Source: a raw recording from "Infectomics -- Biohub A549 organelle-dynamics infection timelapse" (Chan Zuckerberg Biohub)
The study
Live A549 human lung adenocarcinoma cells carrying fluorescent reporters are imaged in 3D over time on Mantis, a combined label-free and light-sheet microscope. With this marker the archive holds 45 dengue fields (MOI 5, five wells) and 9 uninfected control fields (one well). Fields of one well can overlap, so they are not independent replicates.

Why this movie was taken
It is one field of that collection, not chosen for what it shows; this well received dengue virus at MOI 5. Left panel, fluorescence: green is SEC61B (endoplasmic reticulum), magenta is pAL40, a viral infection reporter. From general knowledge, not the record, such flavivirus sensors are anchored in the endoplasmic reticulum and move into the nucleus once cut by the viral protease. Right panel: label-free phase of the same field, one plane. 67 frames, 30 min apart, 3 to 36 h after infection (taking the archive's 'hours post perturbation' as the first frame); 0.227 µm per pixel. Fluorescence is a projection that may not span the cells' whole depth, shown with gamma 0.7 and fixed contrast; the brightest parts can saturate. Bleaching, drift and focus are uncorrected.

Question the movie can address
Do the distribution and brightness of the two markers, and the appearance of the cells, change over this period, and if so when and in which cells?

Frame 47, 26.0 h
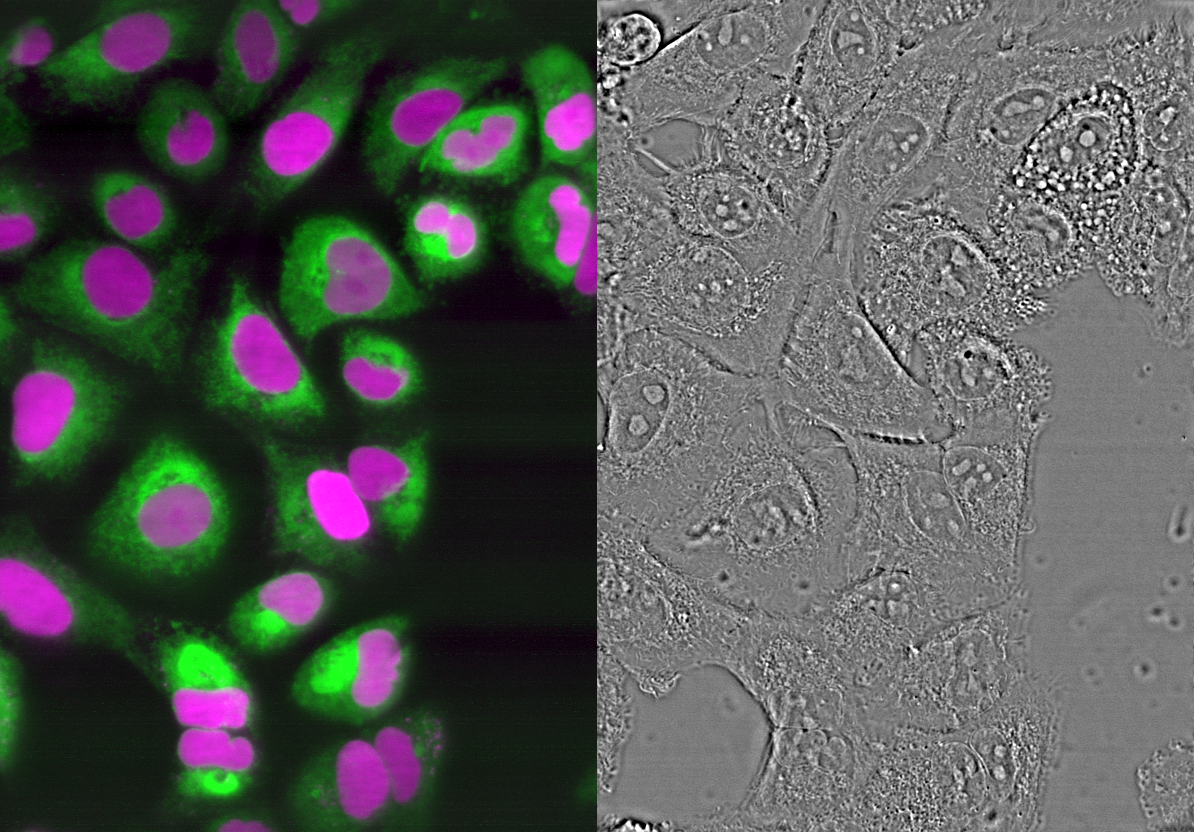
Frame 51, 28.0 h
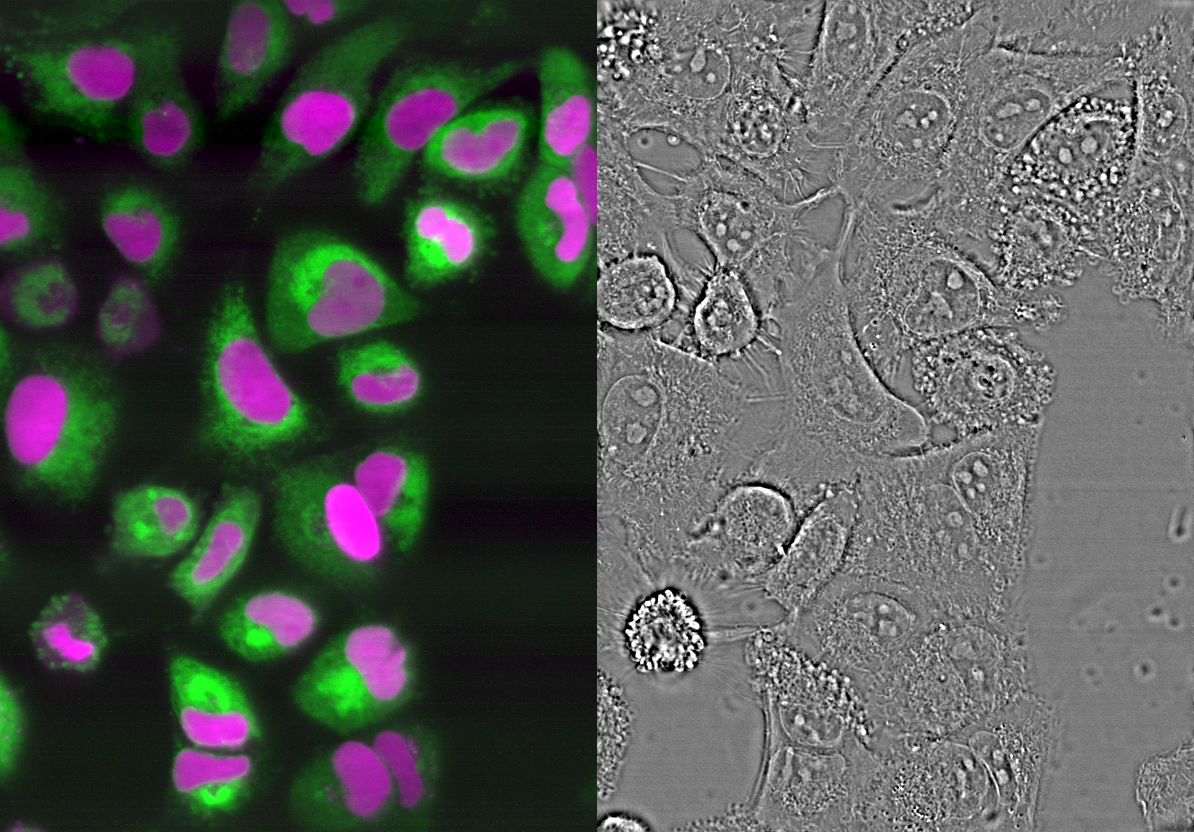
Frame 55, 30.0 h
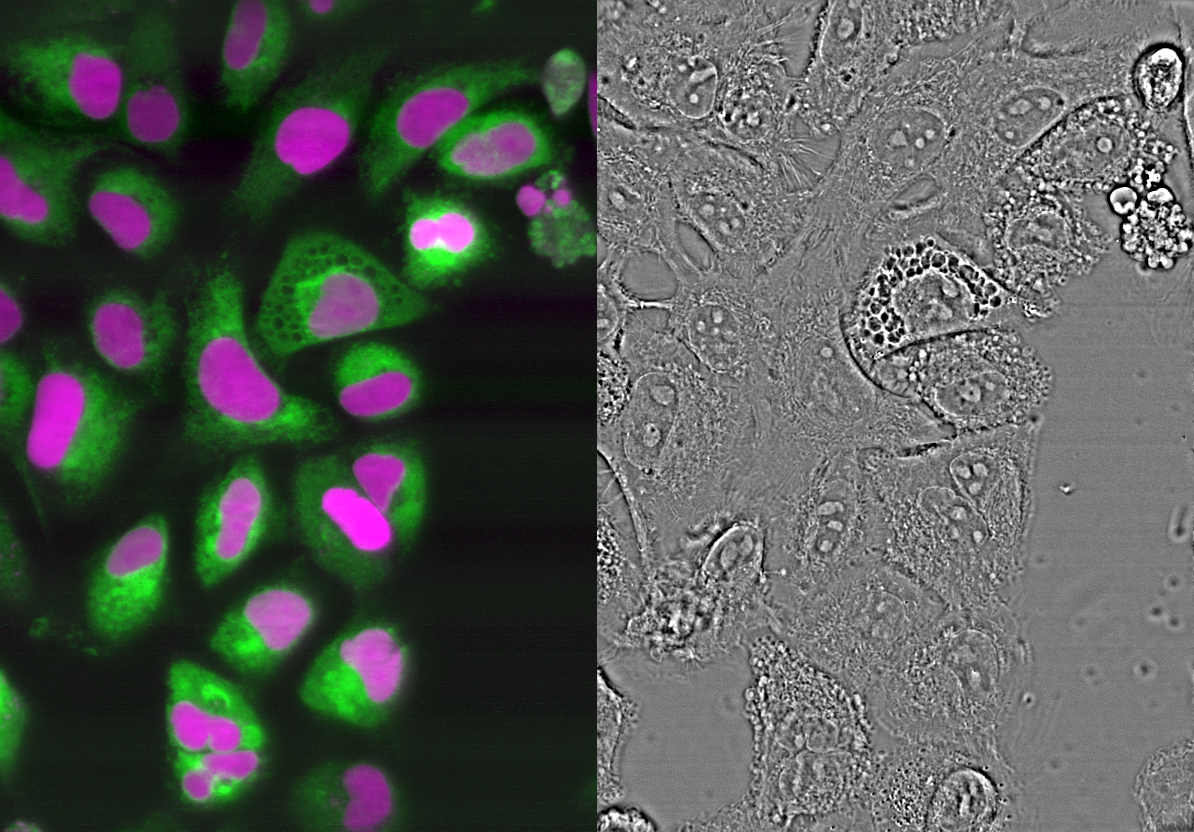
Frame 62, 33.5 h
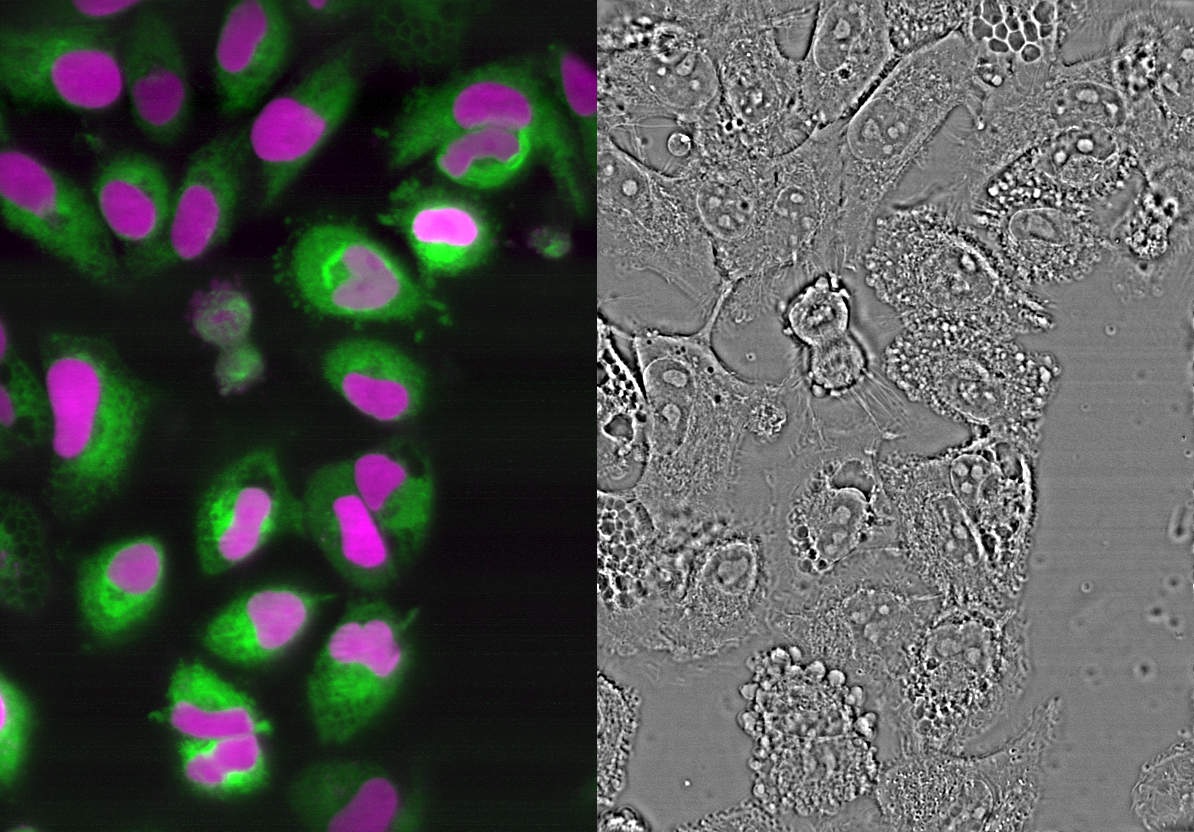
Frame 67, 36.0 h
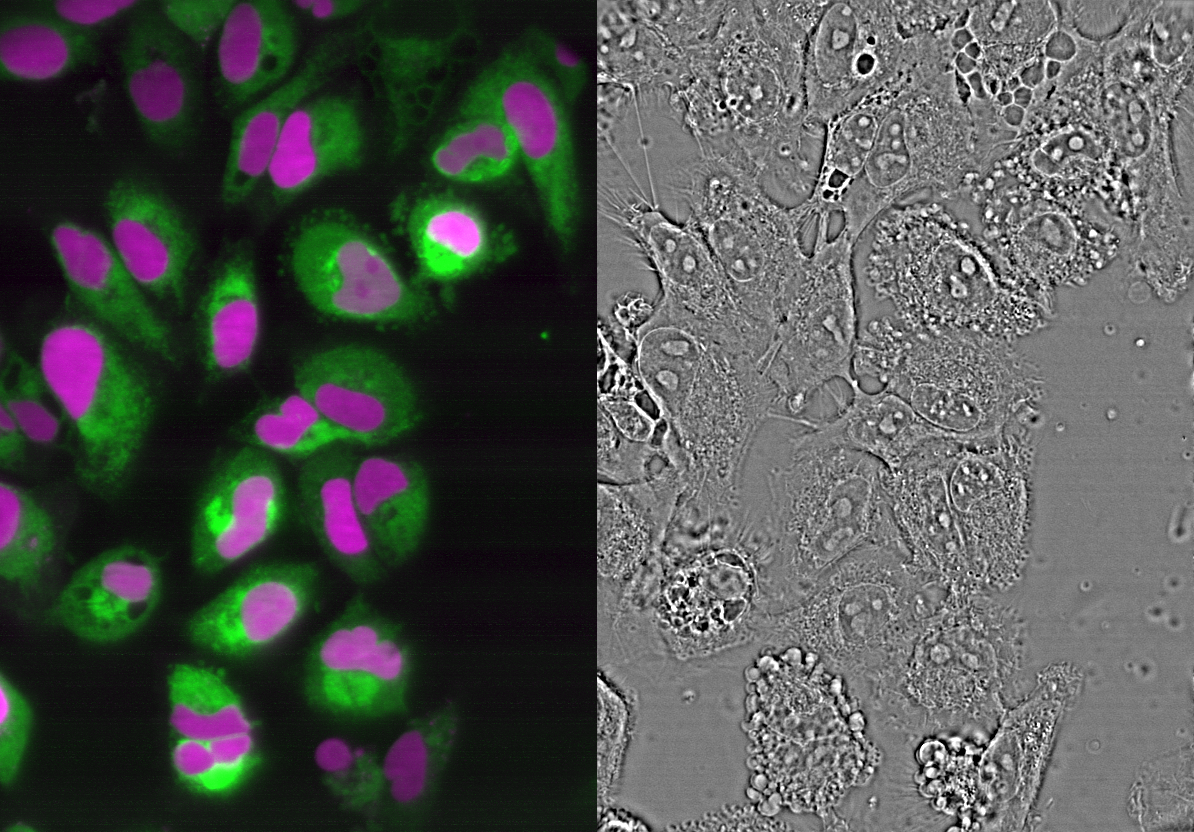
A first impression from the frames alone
Honeycomb vacuolation is a reversible pulse of about 2-3 h with the nuclear envelope intact. In the frames, the broad cell fills with vacuoles from 29 h and has largely cleared them by 32 h. The free-edge cell does so from about 31.5 to 34.5 h, the small central cell from about 32.5 to 34.5 h, and the lower cell from about 34 to 36 h. SEC61B runs between the vacuoles, and pAL40 stays in the nucleus throughout, so the envelope still holds soluble sensor. From general knowledge, the related Zika virus can drive massive ER-derived vacuolation that leads to a paraptosis-like death; here several cells recover. The similar durations suggest (inference) a regulated swelling and resolution of endolysosomes or ER, such as an ion, PIKfyve or macropinocytic imbalance, and not terminal collapse. Edge cells that have not cleared show that the outcome varies.

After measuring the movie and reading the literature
Dengue-infected cells fill with vacuoles, many clear
Late in dengue infection, lung-derived cells can fill with watery bubbles for hours; in 13 of 19 cells followed the visible bubbles then disappeared, but most were watched only briefly afterwards and two of the 13 later broke up or rounded.

What could not be tested comes first: no organelle or viability marker, no time beyond 36 h, no raw z-stack, and only one uninfected well. The claim is therefore about visible vacuoles, not about recovery of health.

Late in dengue infection, single A549 cells fill with round, optically thin vacuoles about 2-3 µm wide and then lose them. This was confirmed in 4 of 4 cells the first reader named. The broad cell went from ordinary cytoplasm at 28.5 h to a honeycomb at 29 h, peaked at 57 dark blobs at 30 h and was back to 13-17 by 32 h; the edge, central and lower cells followed separately, at 31.5-34, 32-34 and 33-36 h. In the broad cell the cleaved sensor stayed nuclear.

Over four infected wells I followed 19 cells: 13 cleared, 4 were still vacuolated at the end and 2 collapsed or rounded while vacuolated (by eye, not exhaustive). Honeycomb with clearing occurred in 3 of 3 other infected movies. Late honeycomb was absent from 2 of 2 uninfected movies, which share a well; each had one cell with a few early vacuoles.

The first reading needs narrowing. '2-3 h' fits the named cells only; others lasted 3.5-5.5 h. Clearing is not shown to be rescue: 1 of 13 cleared cells disintegrated about 3 h later and 1 rounded after 4-5 h; of 5 followed for 3 h or more, 3 stayed intact. Projected nuclear area fell in several cells but not all, and rounding may explain it.

Could the imaging make this? Phase is one plane and the projection may miss depth, so vacuoles could move out of view, and small ones are not counted. SEC61B holes open and close with the phase ones by eye and line up within a pixel, which argues against it, but my automatic hole counter was too insensitive to confirm that. Frames 30 min apart blur onset and end.

The compartment and the cause are untested. The vacuoles lack both markers and have a slightly SEC61B-brighter surround, as expected of either swollen ER or swollen endolysosomes.

Dengue and West Nile vacuolation is in print (PMC5342458), as is Zika vacuolation ending in paraptosis-like death (PMC6971992) and reversible vacuolation with BK polyomavirus (PMC11581322). What remains as new is the single-cell disappearance in dengue infection, not found in limited searches; the main Zika paper could not be opened. It is a new case of a known kind. The next test is LAMP1, an ER-lumen marker, dextran and a viability dye, beyond 36 h, with more uninfected wells.

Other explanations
1) Focus, single plane or projection: under 10%. Phase is one plane, so vacuoles could leave it as a cell changes shape, and vacuoles below about 1.5 µm are not counted. Against: holes open and close in the SEC61B projection by eye too, and cell-free texture is steady (sd 7.4-10.2). But my automatic SEC61B-hole counter did not confirm this (83 to 104, back to about 80), and the neighbour patch rose from 27-30 to 36.9 at f61. 2) Light or culture ageing alone: about 10-15%; 0 of 2 control movies, but one well. 3) Terminal paraptosis-like death: fits 2 of 19 that collapsed or rounded while vacuolated, and cannot be excluded as a delayed outcome in the rest. 4) Swollen ER against swollen endolysosomes or macropinosomes: cannot be told apart; SEC61B is modestly brighter about 0.7 µm outside the vacuole edge (0.25 against 0.20-0.21 in f55), as either would give. 5) Response to lysed neighbours, as in late-wave BK polyomavirus vacuolation: not tested. 6) Retraction or rounding as the cause: nuclear area falls in several but not all cells; one A3 cell vacuolated just after rounding up (30-30.5 h).

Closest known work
Nearest opened for the virus family: PMC5342458 (passages), a review stating that dengue and West Nile viruses induce vacuoles presumably from ER, mechanism unknown, and classing viral vacuolation as irreversible except SV40's early wave. What is left: time-resolved disappearance in single dengue-infected cells. 
PMC6971992 (opened): review of Zika's ER-derived vacuoles ending in paraptosis-like death (Monel 2017). Same look; differs in virus and in being terminal. Monel itself (PMC5470047) could not be opened, so whether it followed dengue or recovery is unchecked. 
Nearest opened for reversibility: PMC11581322 (passages): BK polyomavirus, transient endolysosomal vacuolation mainly reversed by 36 h. Differs: DNA virus, uptake-driven, MOI 100-1000, from 3 h. 
PMC7508361 (passages): Zika, myoblasts, paraptosis-like vacuolation. PMC8121593 (passages): dengue-exposed blood monocytes, fixed smears, TNF-alpha. PMC9640912 (passages): live ER reporter in dengue infection; no hit for 'vacuol'. PMC10803372 (abstract only): drug-induced vacuolation through PIKfyve, rapid and reversible.

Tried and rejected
Against my reading or unusable: 
- SEC61B-hole counter barely changed; fluorescence agreement rests on viewing and on the alignment in a check. 
- Total dark area mixes in dead cells and edges. 
- Clustered-blob count rises late in B2, A4, A3, B4 (maxima 190, 146, 179, 96), but the controls reach 70 and 51 from granular cells, debris and mitosis, so whole-frame counts do not separate B4 cleanly; patches had to be viewed. 
- The blob count keeps a non-zero baseline in the broad cell (16-24 after clearing). 
- Cell area jumped from 1788 to 1214 and 766 µm² because segmentation changed; not used. 
- Edge-cell nuclear area invalid; A4 upper-left nuclear area still falling at the end (85 µm²). 
- Nuclear area did not fall in every cell. 
- A check printed nothing and was rerun; a check (third control) and a check (last search) were refused. 
Fates were judged by eye, unblinded. Fields of a well are not independent; one field per infected well was used.

